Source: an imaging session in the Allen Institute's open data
# A dozing visual cortex keeps its tuning, while its deep cells fade and layer 1 changes its timing

This mouse was meant to watch a repeating sequence of gratings so that its cortex could be surprised by changes in it. For about a quarter of that time it appears to have dozed off instead. It once went 17 minutes without running. Its pupil shrank, its eyelids narrowed, and it stirred only now and then.

The lapse showed that the layers of visual cortex do not wind down together. The deepest cells recorded lost activity over minutes and regained it in about a second whenever the animal stirred. Cells in layer 2/3 barely changed, and the population went on reporting the direction of a grating with 94% accuracy. At the surface, a fifth of the cells in layer 1 fired a burst when a grating ended, just as the cortex beneath them fell quiet. That burst belonged to quiet waking: running nearly abolished it, and it faded as the mouse dozed.

## The circuit and the experiment

Primary visual cortex (V1) receives the eye's signals through the thalamus and passes them to higher areas, including its lateral neighbour LM. In both areas, layer 4 is the main input layer, layer 2/3 communicates with other cortex, and layer 5 carries much of the output. Layer 1 holds few cell bodies, essentially all inhibitory (Machold and colleagues, 2023, eLife). They sit among the upper dendrites of pyramidal cells, where feedback and higher thalamic inputs arrive.

The mouse, a four-month-old male, carried a fast calcium indicator concentrated in the cell bodies of both excitatory and inhibitory neurons. For 74 minutes, 2,185 neurons were imaged about nine times a second at four depths in each area. The depths were about 50 µm (layer 1), 150–160 µm (layer 2/3), 300–320 µm (around layer 4) and 400–430 µm (probably upper layer 5). These layer names are inferred, not confirmed by anatomy, and the shallowest plane in LM may graze the top of layer 2. Activity is given as the percentage change in fluorescence, ΔF/F.

The head-fixed mouse had no task and was free to run on a disc. For 28 minutes it saw gratings drifting at 90°, 45°, 0° and 45°, followed by a grey blank, each lasting 0.27 s. The cycle ran 1,248 times. In 140 cycles the third item was replaced by a 90° grating, a 45° grating, a blank or what was apparently a uniform flash. Other blocks showed 14 directions in random order, either back to back or separated by blanks, and one grating at irregular intervals. Further gratings, a movie and small mapping patches filled the last 22 minutes.

Three states are defined here from behaviour alone. **Running** filled 24% of the session. **Resting** means not running, but within 15 s of a stir, which is a twitch of the disc or an abrupt eyelid movement. **Dozing** means more than a minute without a stir. It totalled 11.5 minutes and covered a quarter of the sequence block. The time between resting and dozing is left unnamed.

In that block the resting pupil was 62% of its running diameter. During dozing the lids were still 72% as far apart as in running, much as at rest, but the pupil could almost never be tracked. Head-fixed mice often fall asleep, and can do so with their eyes open (Turner and colleagues, 2020, eLife). Without electrical recordings, sleep here is a likely reading and no more.

## 1. The deepest cells run down during stillness and are reset by a stir

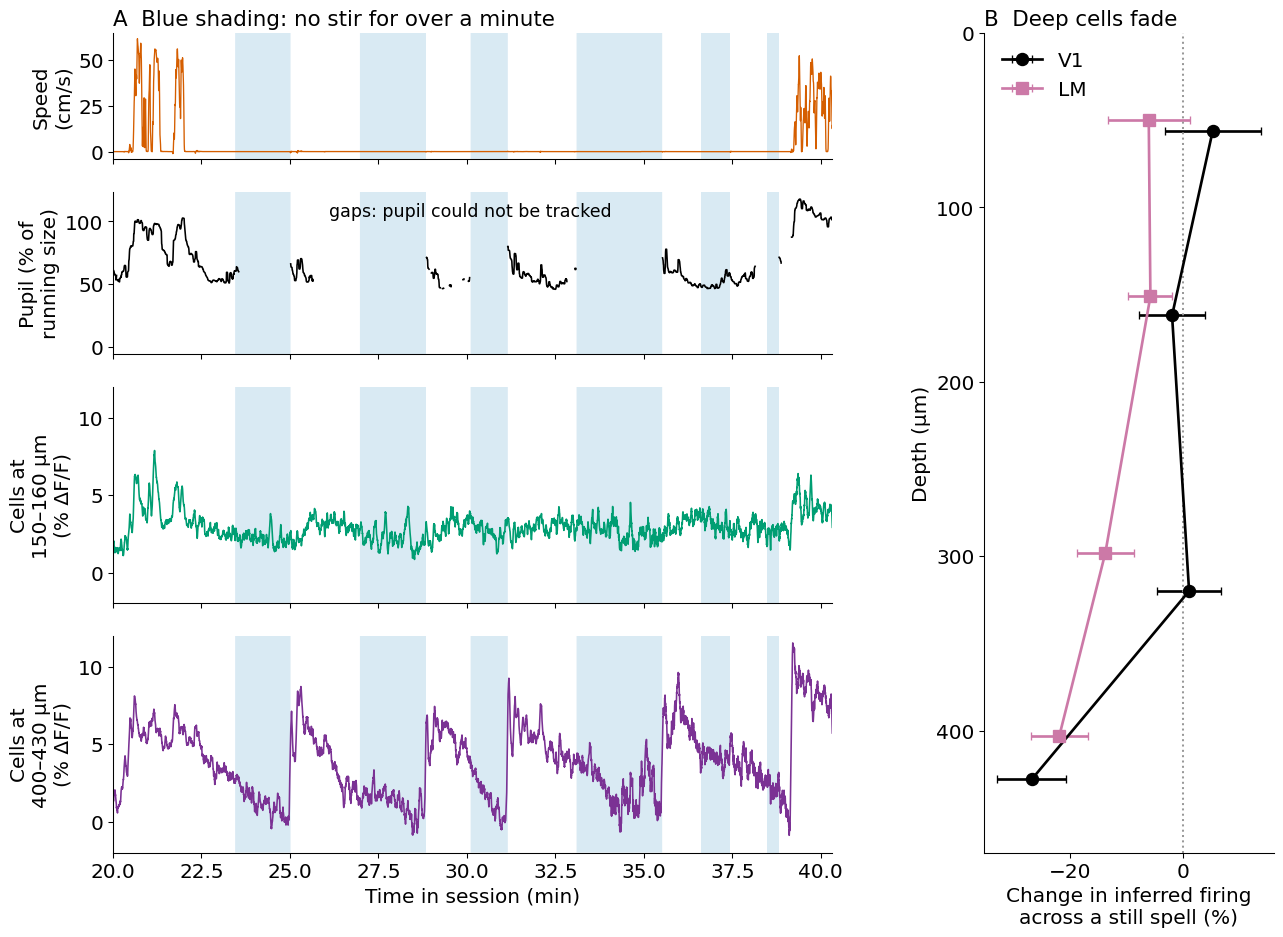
The cells at 400–430 µm traced a sawtooth. Across 11 motionless spells lasting 79 to 205 s, their firing, as inferred from calcium, fell by 27% in V1 and 22% in LM. In layer 2/3 it fell by only 2% and 6%. At 300–320 µm it fell by 14% in LM and did not change in V1. The deepest cells declined more than layer 2/3 in 10 of the 11 spells. Of these 544 deep cells, 43% declined consistently and 0.4% rose. The sawtooth was clearest in the stretch shown, where a spell cost about 3% ΔF/F, against about 1% earlier in the session.

Recovery was abrupt. At each of 15 stirs that ended a long stillness, the deepest cells jumped, by 4.3% ΔF/F on average over the first 1.4 s. Layer 2/3 rose by about 1% or less. No running was needed.

The rise usually began just before the stir could be seen. The deep cells gained about 1.5% in the preceding 1.4 s, although fainter movements may already have started. Running was announced by the pupil. It had widened by 14% in the last second before a bout and grew before 19 of 21 bouts, although small fidgets had often begun by then.

Cells also became more synchronous as arousal fell, most of all at 320 µm in V1. There the average correlation between pairs of cells, apart from their shared stimulus response, rose from 0.01 in running to 0.05 at rest and 0.09 in dozing. At a similar depth in LM it reached only 0.02, and nowhere else did it exceed about 0.04.

Blood vessels dilate during sleep and could dim deep cells, which may contribute to the sawtooth. Dimming is unlikely to be the whole explanation, because the most active quarter of deep cells lost three times as much as the least active quarter. A slow drift of focus would not reset at each stir. A plausible cause is a gradual withdrawal of arousal signals such as acetylcholine and noradrenaline, if the ongoing firing of deep cells depends on them more than that of superficial cells. Those signals were not measured.

## 2. The dozing cortex still reports what is on the screen

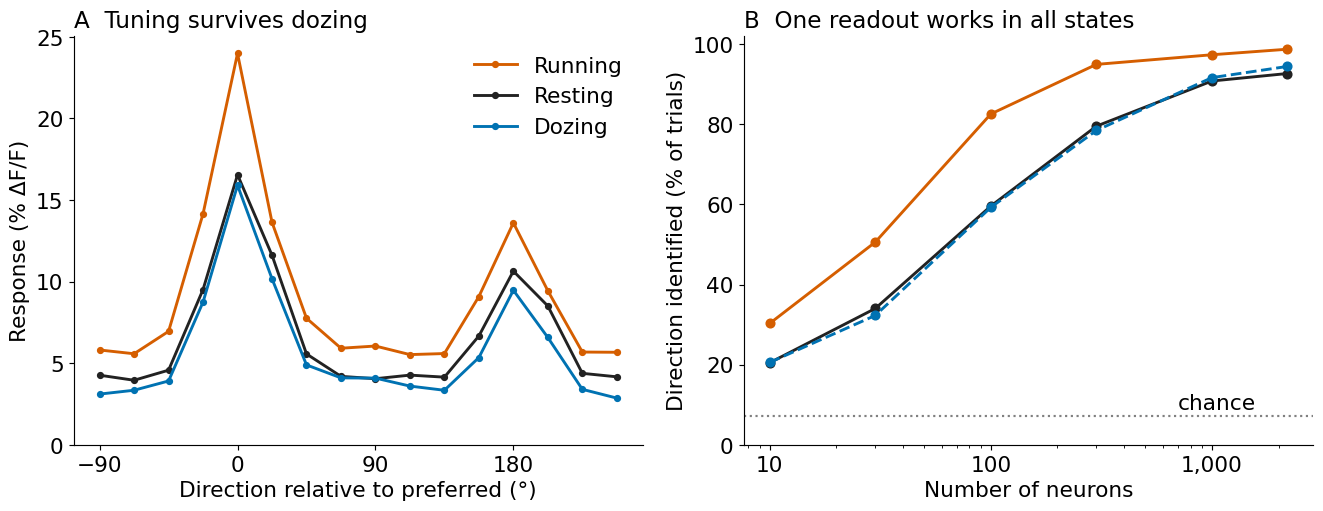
Most neurons, 78%, were tuned to the direction of a grating. Within one six-minute block that contained all three states, with the running confined to its end, their response to their preferred direction averaged 24.0% ΔF/F in running, 16.5% at rest and 15.9% in dozing. Resting responses were thus about a third smaller than running ones. Dozing cost these cells little more, and their tuning kept its shape. Only the deepest cells fell clearly further, by about a quarter, partly because they started from a lower baseline.

The population pattern also kept its meaning. A readout built from running trials half an hour earlier identified which of 14 directions was showing on 99% of running trials, 93% of resting trials and 94% of the 198 dozing trials. Chance is 7%. With only 100 cells, the scores were 83%, 60% and 59%, so the large population was not hiding a loss between resting and dozing.

The signal also reached beyond V1. During dozing, LM alone gave 94% and V1 alone gave 83%. The deepest cells gave 89% despite their fading activity, compared with 94% at rest.

Sound representations in mouse auditory cortex likewise keep their structure in slow-wave sleep, although there the responses weaken and sometimes fail (Muller and colleagues, 2025, Advanced Science). Here, strong gratings probably drove the feedforward pathway hard enough to pass a drowsy thalamus. If this mouse was cut off from the scene, the cut lay beyond LM or affected something subtler than the direction of a high-contrast grating.

## 3. Layer 1 cells fire as the cortex beneath them falls quiet

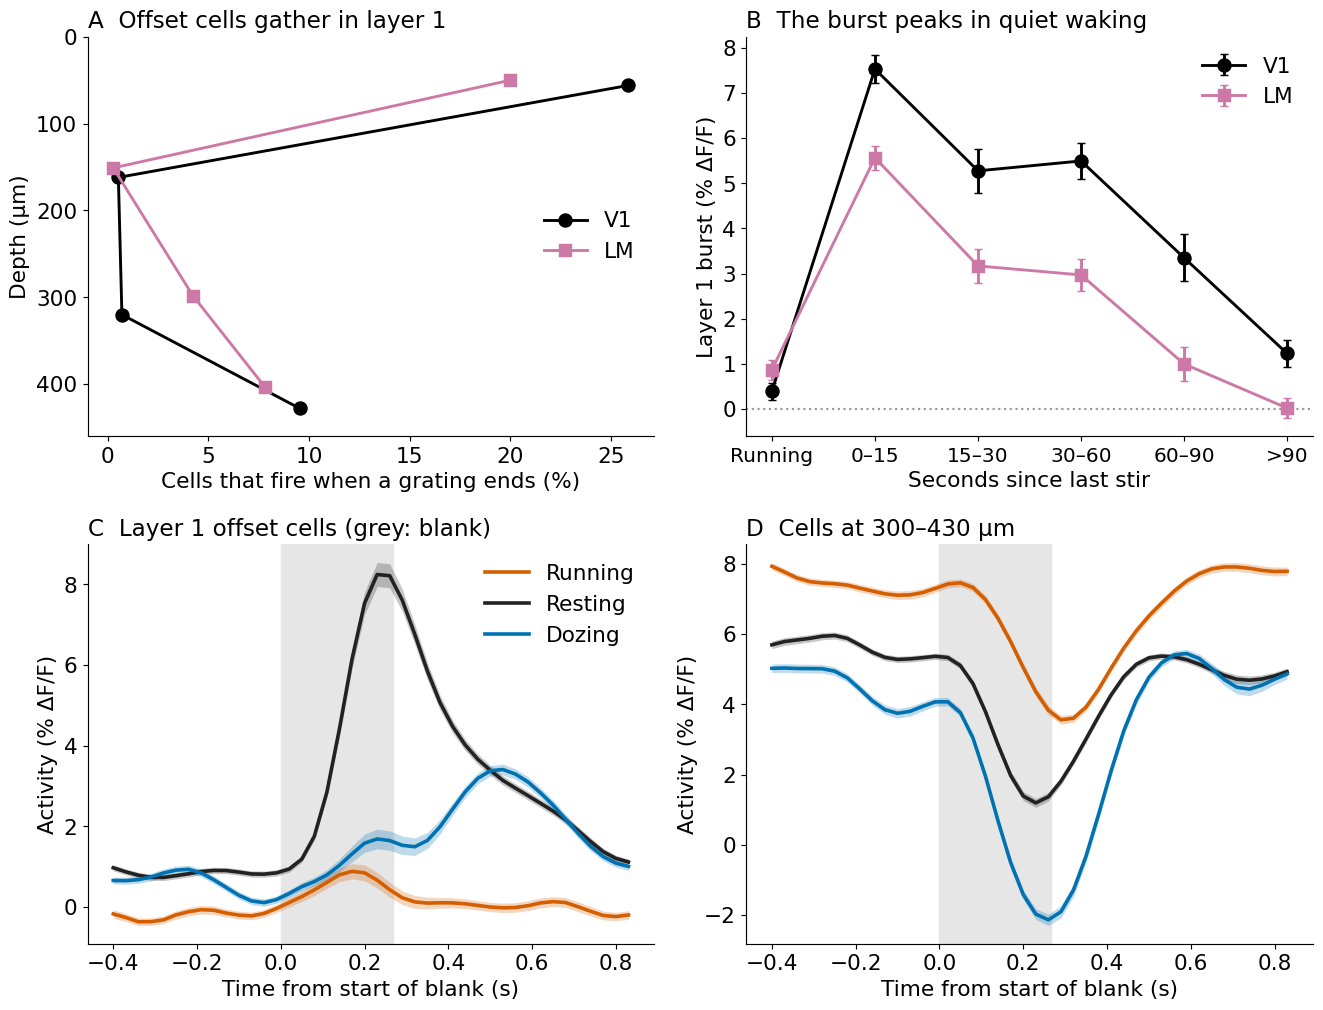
When a grating gave way to grey, most of the cortex dropped in activity. A group of cells in layer 1 did the opposite, with a brief burst that peaked 0.24 s after the grating ended. These offset cells made up 36 of the 163 layer 1 cells: 26% in V1 and 20% in LM. Only 100 µm lower, just 3 of 726 cells behaved this way. Offset responses reappeared in 9% of the deepest cells.

The 36 cells were identified with irregularly timed gratings, and 33 of them also burst in the regular blank of the sequence. Their signal was nine times larger than that of the surrounding tissue, so it was neither background fluorescence nor stray light from the screen. It was just as large when the mouse had not moved for several seconds.

The burst varied greatly from one blank to the next, and it varied in both areas together. At rest, its size in V1 and in LM correlated at 0.69, compared with 0.34 for the other layer 1 cells and about zero for mismatched cycles. The dips in the cells at 300–430 µm were shared between the areas almost as strongly (0.60). Yet larger bursts came with only slightly deeper dips (correlation about −0.2).

The offset cells therefore seem to share an input or a network state that spans both areas. Higher visual thalamus is a candidate source, since it projects to layer 1. Their position suggests that they are inhibitory, and neurogliaform cells, a common type in this layer, inhibit their surroundings broadly. They could help to deepen the pause, but their type and their effect on other cells are guesses.

## 4. The layer 1 burst is largest at a middle level of arousal

The same blank, at the same point in the sequence, raised the offset cells by 6.4% ΔF/F at rest, 0.7% in running and 1–2% in dozing. Resting beat running in 34 of the 36 cells and beat dozing in 35. The burst shrank as stillness lengthened, and after 90 s it had all but vanished in LM. Dozing roughly halved it in the first half of the block and nearly abolished it in the second. It typically returned after the next stir, and at rest it was as large late in the block as early. Blanks in the random stream confirmed the effect of running: 7.4% at rest against 0.4% on the move.

The deeper cells followed a different rule. Their dip during the blank grew steadily as arousal fell, from 2.7% in running to 3.6% at rest and 5.4% in dozing. The deepest pauses thus came with hardly any layer 1 burst, so that burst cannot be what the pause requires.

In dozing, the offset cells did not simply go silent. They reached a smaller peak about 0.5 s after the blank began, once the next grating had arrived and the deeper cells were recovering. The same cells fired against the population at rest and with it in dozing. Putative neurogliaform cells in deeper layers show a similar rebound just after the silent periods of sleep (Machold and colleagues, 2023).

The burst stood out less after brief, isolated gratings that changed direction on each trial. It added only about 2% in both resting and running, largely because the resting cells were already active before the grating ended. The level they reached still followed the same order: 7% at rest, 4% in running and under 2% in dozing.

Awake mouse visual cortex can enter a 3–5 Hz rhythm that is triggered by visual stimuli, reduces responsiveness and involves the thalamus (Einstein and colleagues, 2017, Journal of Neuroscience; Nestvogel and McCormick, 2022, Neuron). A plausible guess is that the layer 1 burst marks the start of such an event. Imaging at this speed cannot resolve the rhythm well enough to test that.

## 5. Repeating a grating interrupts the resting cortex

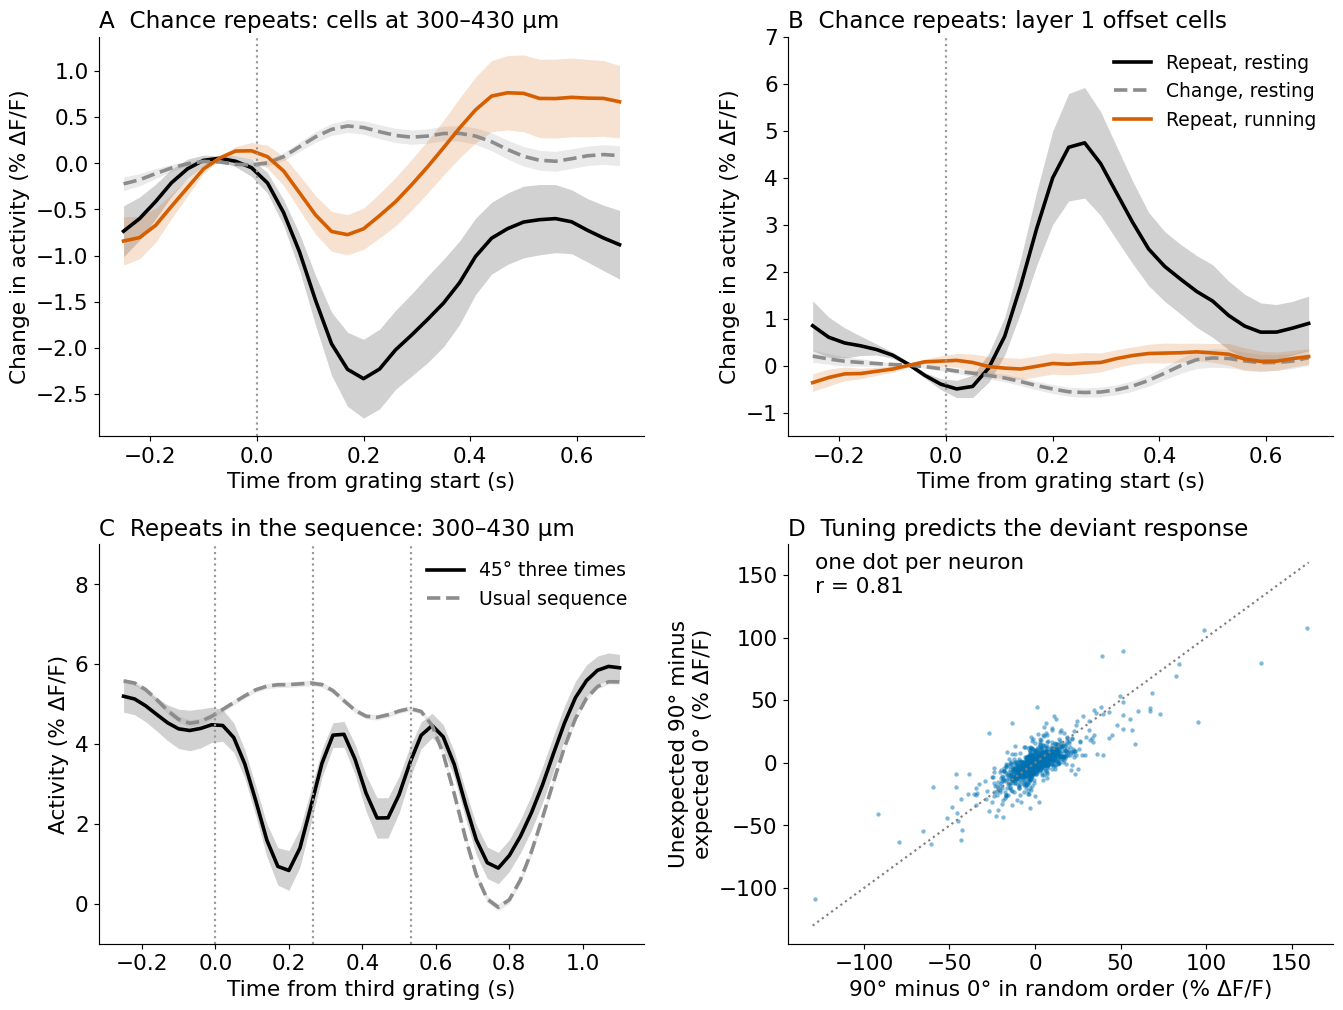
In the random stream, a grating sometimes followed itself by chance. At rest, these 32 repeats acted like a weak blank, although no grey was scheduled between the gratings. Cells at 300–430 µm dipped by 2.0% ΔF/F, whereas a change of direction raised them by 0.4%. The layer 1 offset cells rose by 3.9%, whereas a change lowered them by 0.5%. Repeats with the largest bursts had the deepest dips (correlation −0.69). During running, repeats caused a dip of only 0.6% and no burst.

This was not simply fatigue in the cells that had just responded. Cells that preferred the repeated grating showed no clear dip. Cells that preferred none of the last three gratings fell by 1.7%, against 0.2% after a change. Keeping the orientation but reversing the direction caused no dip at rest.

The sequence contained the same event, because substituting 45° for the third item put three 45° gratings in a row. When the mouse was not running, the deeper cells dipped on 27 of 30 such trials, by 2.9% on average, and dipped again at the second repeat. The layer 1 response to the first repeat was weak and unreliable here.

Since chance repeats produce the dip too, it needs no learned expectation. Each grating apparently restarted from the same position after drifting about half a cycle, so a repeat probably swapped the light and dark stripes abruptly. One guess is that this jump briefly interrupts the input without recruiting a new set of cells. A resting network may amplify such a gap into a wider pause, while an aroused one rides through it.

## 6. Broken sequences mostly evoke ordinary visual responses

An unexpected 90° grating raised activity in 16% of neurons and lowered it in nearly a quarter, compared with the expected 0° grating. The population mean did not move (−0.2 ± 0.2% ΔF/F). Which cells rose or fell was largely predicted by their responses to the same two gratings in random order (correlation 0.81, last panel above). The cells that preferred 90° signalled the substitution as strongly in dozing as at rest, though only eight dozing trials tested this.

Those cells added no clear surprise signal. Their fluorescence was 13% higher for the misplaced grating than for the same grating at the start of the cycle, but calcium from that first response, half a second earlier, had not yet cleared. Their inferred firing was about a tenth lower the second time, and their response was about a fifth smaller than in the random stream. Adaptation to the first grating could have hidden a small excess. Of the 348 cells excited by the substitution, only 13 exceeded both their response at the start of the cycle and their response in the random stream.

When the third grating was omitted, the cells that preferred it did not fill it in: their activity was −0.3%, against the usual 10.5%. Mean activity was the same as in the scheduled blank. Layer 1 ran opposite to a surprise signal. On 11 resting trials its offset cells gave 0.5% to the unexpected blank and 6.4% to the preceding scheduled one. The next scheduled blank, after just one more grating, drew a full burst of about 6%, so the cells do not need a long run of gratings. Unpredictable blanks in the random stream also drove them fully. They may have been recovering from their last burst, or have locked to the rhythm of the cycle, but both ideas are guesses.

The mouse seemed equally unmoved. After at least 10 s of stillness, it stirred within 2 s of 4.6% of altered cycles and 4.5% of normal ones, and its pupil, when it could be tracked, did not dilate. Fixed tuning and recent stimulation account for most of these responses. An alert or trained animal might differ, since only 16 of the 140 substitutions occurred during running.

## What this session suggests

In this one mouse, the circuit changed with behavioural state in at least three separable ways. The strength of tuned responses changed mainly between running and resting. The ongoing activity of the deepest cells kept falling for minutes after the animal became still. The layer 1 burst peaked between the two extremes. Resting and dozing looked the same on the running disc and nearly the same in the code for direction, yet deep cells and layer 1 cells told them apart clearly.

